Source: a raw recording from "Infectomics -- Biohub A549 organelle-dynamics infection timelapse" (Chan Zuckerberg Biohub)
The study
Live A549 human lung adenocarcinoma cells carrying fluorescent reporters were imaged in 3D over time on a correlative label-free and light-sheet microscope. The collection follows organelles with and without virus; with this marker there are 30 Zika fields (MOI 5, five wells) and 6 uninfected fields (one well).

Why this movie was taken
It is one Zika field, well A4, not chosen for what it shows. Left: fluorescence, green = TOMM20 (mitochondria), magenta = pAL17 (viral infection reporter). The record does not explain pAL17's design; from general knowledge, flavivirus sensors of this kind are anchored in the endoplasmic reticulum and move into the nucleus once the viral protease cuts them. Right: label-free phase, one plane of the same field. 61 frames, 30 min apart, 5 to 35 h after infection (taking the archive's 'hours post perturbation' as the first frame); 0.227 µm per pixel. Virus was added before filming. Fluorescence is a projection that may not span the cells' whole depth, shown at fixed contrast with gamma 0.7; the brightest parts can saturate. Bleaching, drift and focus are uncorrected. Fields of one well may overlap.

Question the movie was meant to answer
Do the reporter's location and brightness, the mitochondria and the cells' shape or number change over these 30 h, and if so, when and in which cells?

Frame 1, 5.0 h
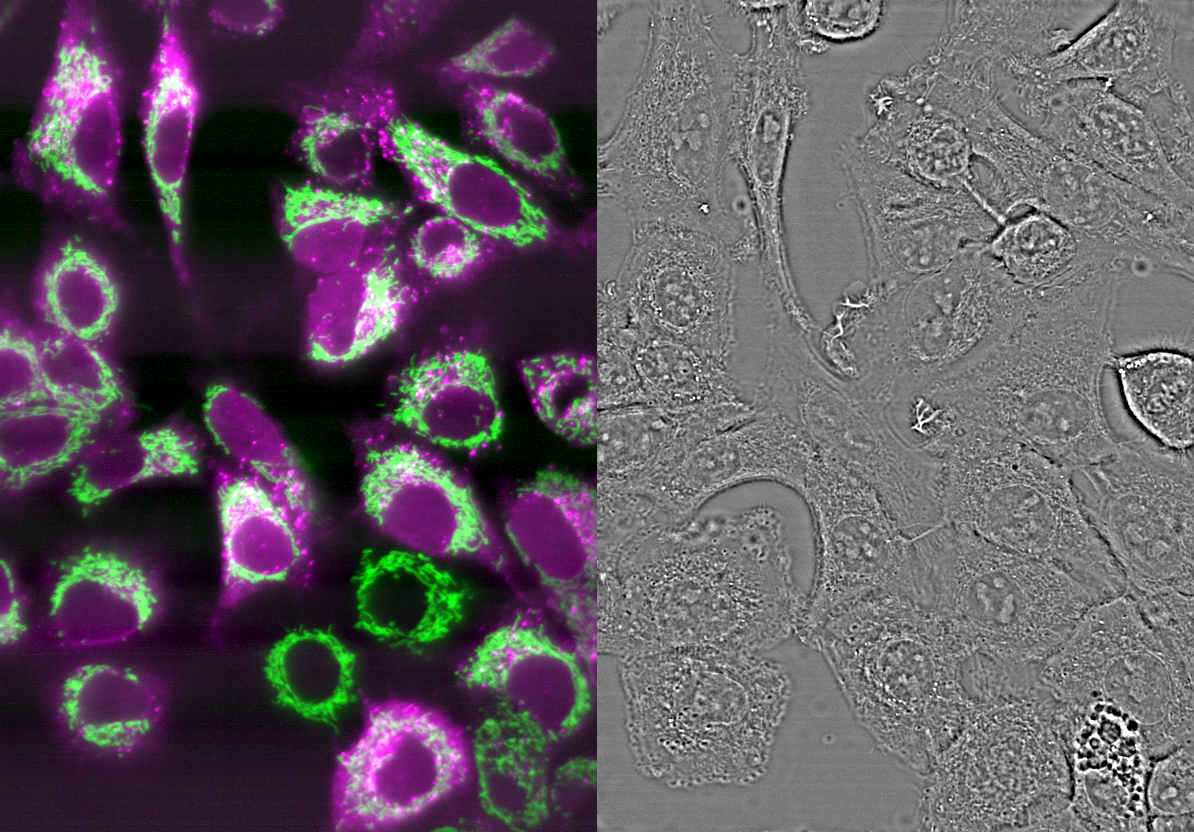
These A549 cells are alveolar-type carcinoma cells, and most are still spread and attached five hours after meeting Zika virus. Zika enters by endocytosis, then its RNA is translated and copied on remodelled endoplasmic reticulum (ER), where the viral NS2B-NS3 protease cuts the polyprotein. If pAL17 is a typical ER-anchored sensor, that protease should also release its fluorescent part into the nucleus, as in a published design (PMC9640912). TOMM20, a receptor of the outer-membrane import machinery, outlines mitochondria, whose network reflects the balance of fusion, fission and transport.

Mitochondria now form mostly threads and short rods, gathered around or to one side of each nucleus, with no general fragmentation or collapse. pAL17 varies greatly between cells: some hold it brightly in the cytoplasm and in puncta, while two neighbouring cells show almost none and could not report infection. Many nuclei already carry a smooth, moderate signal. Uninfected fields look the same at this time, so most of it is probably baseline leakage, overlying cytoplasm in the projection or uncut reporter; only a later rise in nuclear over cytoplasmic signal would argue for protease activity.

Phase shows intact nuclei with nucleoli, a few rounded cells, two cells joined by a thin bridge, possibly left from division, and one heavily vacuolated cell with little pAL17. With virus already present, none of these can yet be attributed to infection.

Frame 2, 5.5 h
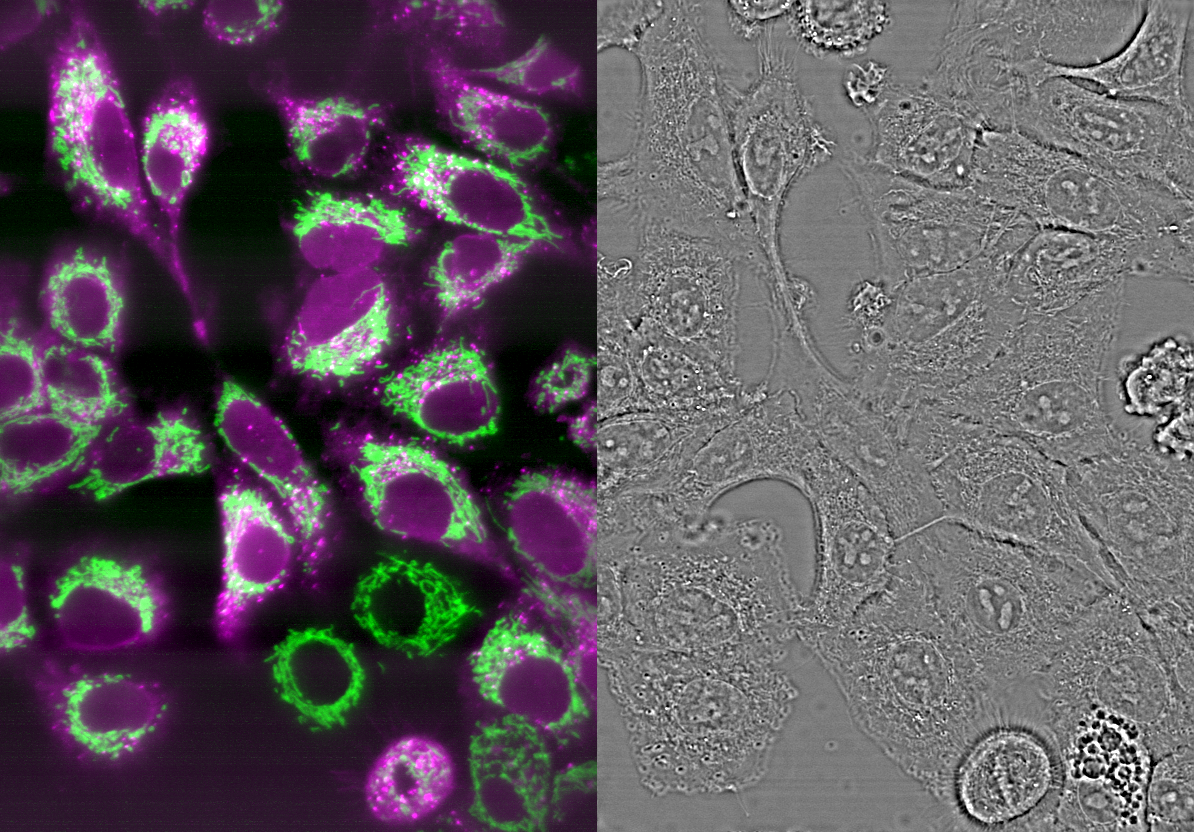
Cell division, not a visible infection response, explains the clearest changes. The strongly pAL17-positive cell at the lower edge has gone from spread to round in 30 minutes. Phase now shows a central bar, probably its metaphase plate, and the smooth nuclear reporter has given way to a dark, irregular core, as expected when the nuclear envelope opens and condensed chromosomes exclude the protein. Its mitochondria are dispersed around that core. The bridged pair has lost its visible bridge and flattened, with nucleoli in both nuclei, supporting the earlier idea that they are daughters finishing division.

The refractile cell at the right margin has become two blebbing lobes; this could be cytokinesis, where cortical tension often drives blebbing, or early apoptosis. Renewed spreading would favour division. The elongated cell has shortened into a teardrop, drawing its mitochondria out of its long process, probably by actomyosin contraction during migration.

Elsewhere, mitochondria remain threadlike and nuclear pAL17 shows no clear rise, so protease activity is still not evident.

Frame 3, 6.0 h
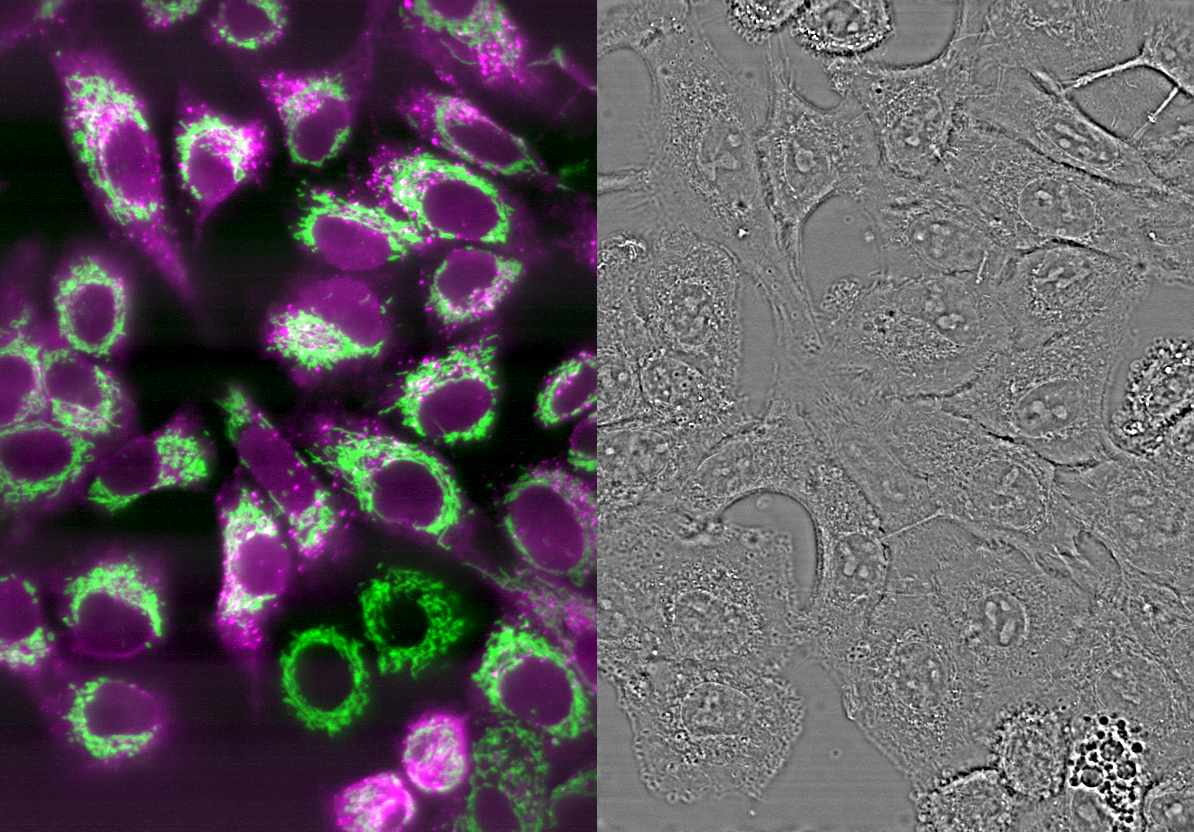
Division finishes in the strongly pAL17-positive cell at the lower edge: one round metaphase-like cell has become two round daughters within 30 minutes, confirming mitosis. Each inherits mitochondria and bright reporter. Their brightness probably reflects a thick, rounded shape that stacks cytoplasm in the projection, so it is not evidence of protease cleavage. Their rough, blebbed edges fit the high cortical tension of cytokinesis.

The lobed cell at the right margin now favours division over apoptosis: mitochondria ring a distinct nucleus in one lobe, another mitochondria-bearing body lies beside it, and blebbing has eased, though both are still to spread fully.

The small teardrop cell has pulled in most of its long tail, as expected of rear retraction in a migrating cell. In the central pair, the nuclei have moved apart, and the lower cell's mitochondria have shifted around its nucleus.

Elsewhere, mitochondria stay threadlike, the two pAL17-poor cells stay dark, and nuclear reporter shows no clear rise, so infection is still not evident.

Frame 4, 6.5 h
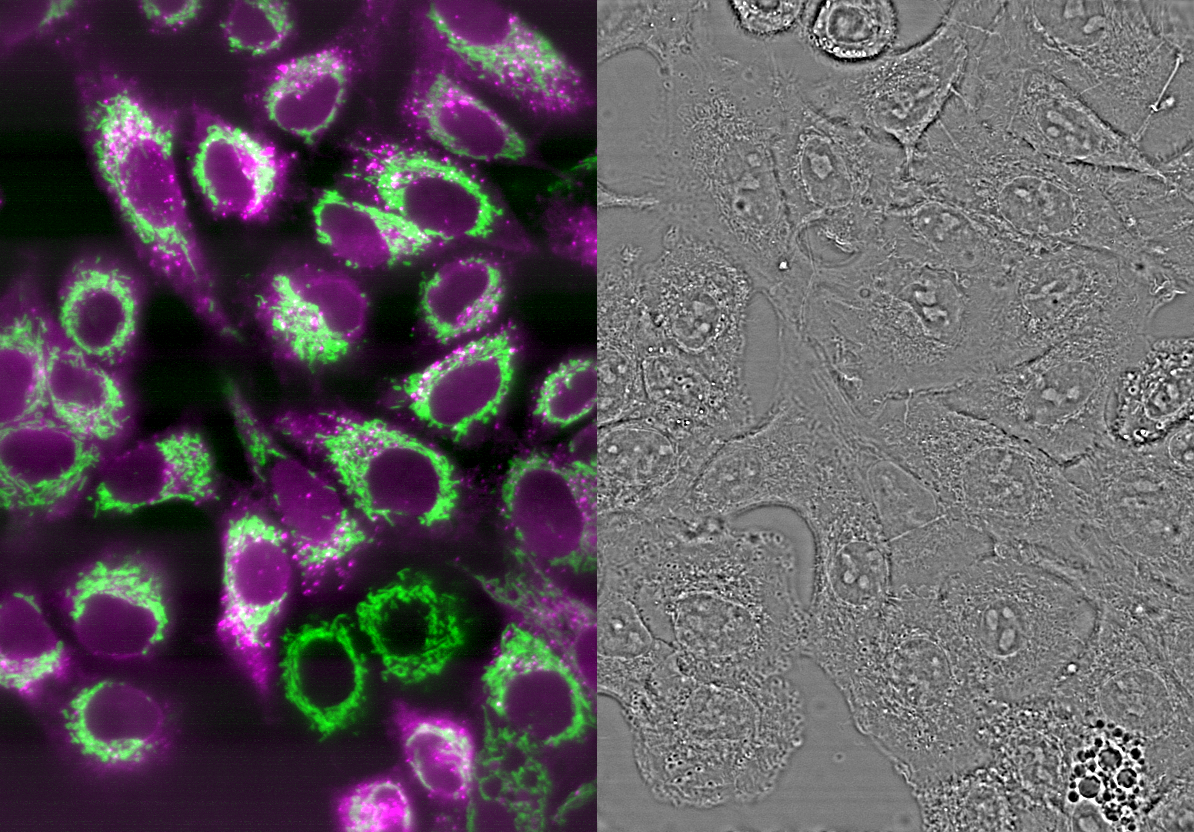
The lower-edge daughters are re-entering interphase. The upper one has lost its rough, rounded rim in phase, and its mitochondria now surround a smooth nucleus with moderate pAL17 signal. This fits a rebuilt nuclear envelope and readmitted reporter, so nuclear signal here can follow mitosis without viral cleavage. The mitochondria-bearing bodies at the right margin are still refractile and only partly spread, so whether they are dividing or dying is still unproven.

The teardrop cell has now lost its tail. Its mitochondria encircle the nucleus, and pAL17 is concentrated beside it, probably because ER and vesicles were drawn in with the contracting rear. The elongated cell next to it does the opposite, extending mitochondrial threads into its process, probably along microtubules. In the central cell with one-sided mitochondria, pAL17 now traces a faint nuclear rim, as expected of reporter in the nuclear envelope, which is continuous with the ER.

No cell shows a clear nuclear gain attributable to protease, and mitochondrial networks remain threadlike.

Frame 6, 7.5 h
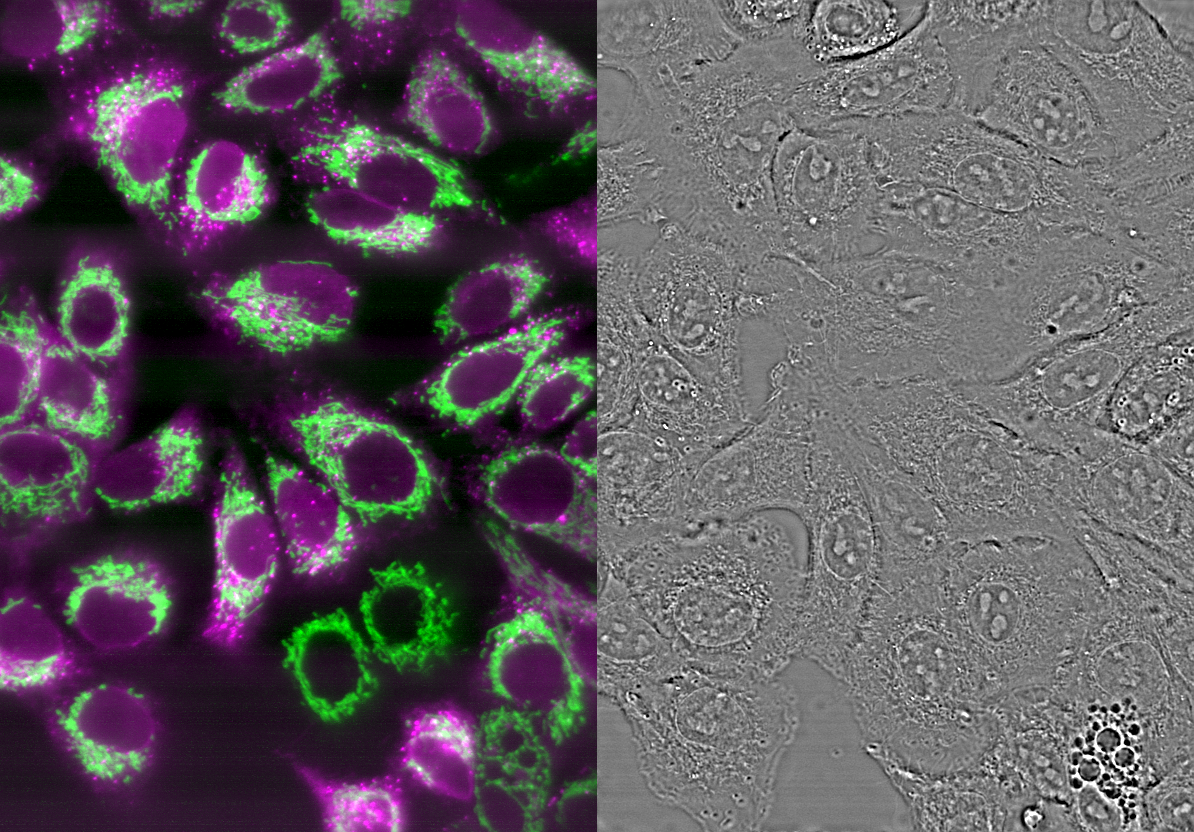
Cell migration and post-mitotic spreading still dominate. The elongated cell near the upper left withdraws its long process over the hour, and its mitochondria gather beside the nucleus, reversing the extension seen earlier. This fits rear retraction driven by actomyosin. Its nucleus now shows smoother pAL17, about 40% brighter than an hour ago, and the compact former teardrop cell beside it gains about half as much. They are the first candidates for protease release. However, their shapes changed at the same time, so thicker cells or shifted nuclei could also raise the projected signal; only persistence after respreading would support cleavage.

In the central cell, mitochondria fan out along the oval nucleus as distinct threads, so the network is being rearranged rather than fragmented. In the close pair, the nuclei have slid against each other; the brighter pAL17 line between them belongs to a rim around the whole lower nucleus, as expected of reporter in the nuclear envelope.

The right-margin cell is flattening and less refractile, which further favours completed division over apoptosis. The lower daughter at the bottom edge extends a pointed protrusion as it spreads. The two pAL17-poor cells remain dark, and no field-wide nuclear rise is evident.

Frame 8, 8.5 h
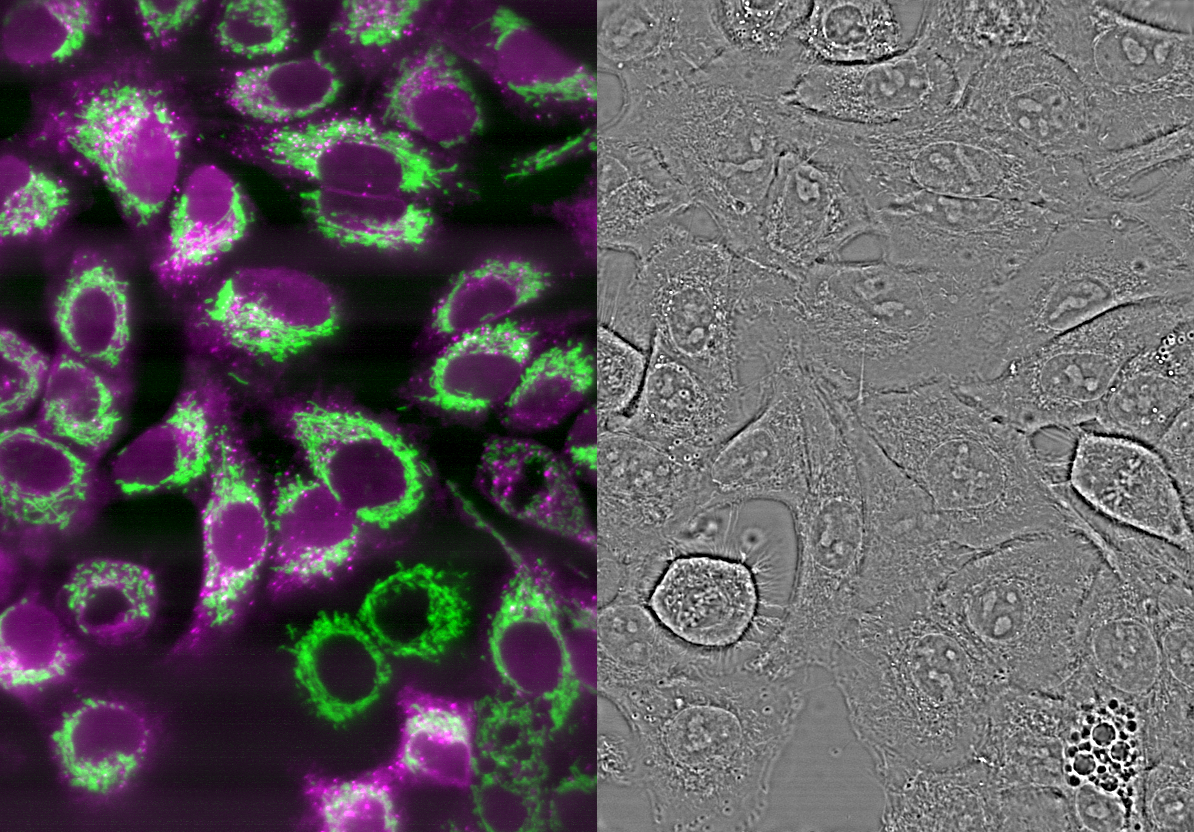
At least one more cell enters mitosis, and a second probably does, both in the last half hour. In the right-hand cell, the smooth nuclear pAL17 present at 8.0 h gives way to a dark, irregular core surrounded by reporter puncta and scattered mitochondria. Phase shows a rounded-up body with coarse internal structure. This fits nuclear envelope breakdown, with condensed chromosomes excluding the reporter.

The lower-left cell also contracts abruptly, leaving fine retraction fibres that still mark its former footprint. Its mitochondria close around a smaller, uneven core, so early mitosis is likely, but stress-induced rounding remains possible until it divides or respreads. A cell at the left edge has become refractile too, but is cut off by the field boundary.

Both upper-left candidates keep gaining smooth nuclear pAL17. In the compact former teardrop cell, mitochondria and puncta gather at the pole opposite the nucleus; in its upper-left neighbour, the formerly elongated cell, puncta remain beside the nucleus. An hour's persistence weakens the transient-shape explanation, but both cells are still less extended than before, so cleavage is unproven. Elsewhere mitochondria stay mostly threadlike, with no general nuclear rise.

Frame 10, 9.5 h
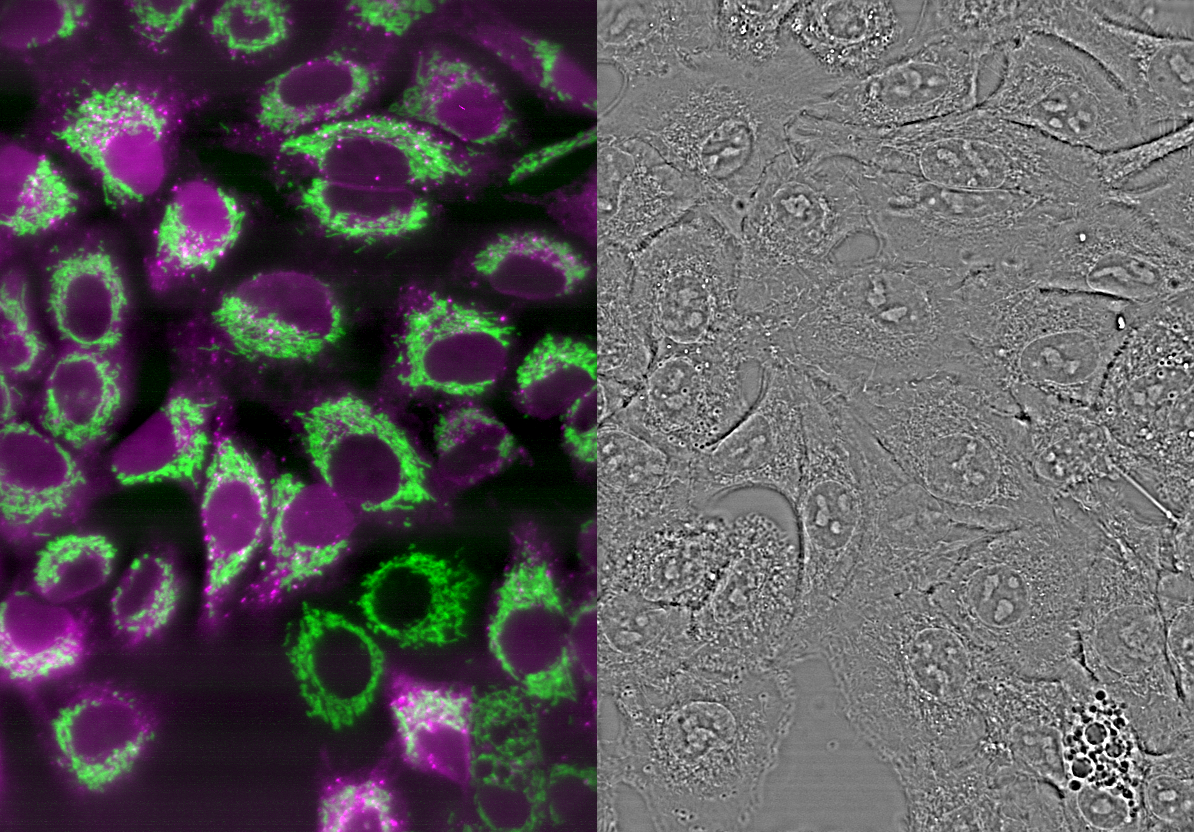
Both suspected mitoses have completed, so division rather than stress explains the earlier rounding. Half an hour after contracting, the lower-left cell had become two daughters. They have now respread into the parent's old footprint, with TOMM20-marked mitochondria curving around separate nuclei. The right-hand cell also split, and a taut, thin strand now runs from its flattening daughter toward the right margin, probably the intercellular bridge left by cytokinesis. The daughters' nuclei regain only modest, smooth pAL17, as expected from rebuilt envelopes without much cleavage. Active cell cycling shows that infection has not visibly arrested these cells.

The lower-right cell withdraws its long mitochondria-bearing process, gathering the network above its nucleus.

The compact upper-left candidate has flattened and broadened in phase, yet its nucleus stays bright, while pAL17 at its lower pole weakens. Its upper-left neighbour, the formerly elongated cell, has gained more: its nuclear pAL17 is nearly double that at 6.5 h, although the nucleus has also become more compact. A nuclear rise as cytoplasmic puncta thin strengthens the case for protease release in both. Elsewhere nuclear signal is steady and mitochondria remain threadlike.

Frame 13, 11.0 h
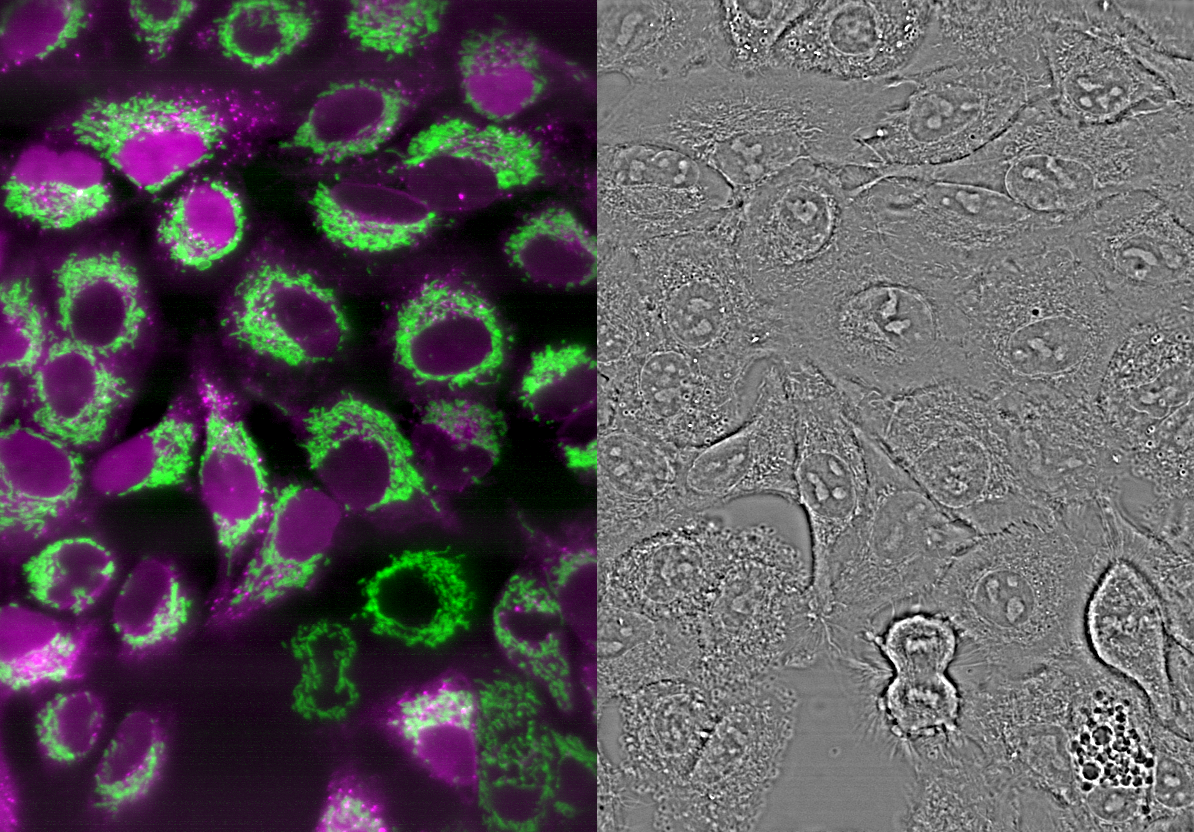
Reporter release now looks likely in a small upper-left cluster. In the upper-left neighbour, nuclear pAL17 brightens steadily while the cell stays spread, its mitochondria fan out and puncta persist in the cytoplasm. The compact candidate keeps its bright nucleus as surrounding puncta thin, and a bright, lobed nucleus has moved in from the left edge. This fits NS2B-NS3 cleavage in some cells, and a similar sensor began moving into nuclei about 8 h after infection with the related dengue virus (PMC9640912), though unequal reporter expression could contribute. Most other nuclei show no comparable rise.

Division continues alongside. Another lower-left cell, nearer the bottom edge than the earlier pair, blurs its nuclear outline by 10.0 h; it becomes two blebbing daughters at 10.5 h, then respreads. One pAL17-poor cell, still flat at 10.5 h, is now furrowed between two chromatin masses and anchored by retraction fibres. Its dimmer TOMM20 probably reflects rounding out of the projected depth, not mitochondrial loss. The lower-right cell has just contracted with an irregular core, so early mitosis is probable.

As the close pair's nuclei separate, the pAL17 line stays on the lower nucleus, confirming a nuclear-envelope rim.

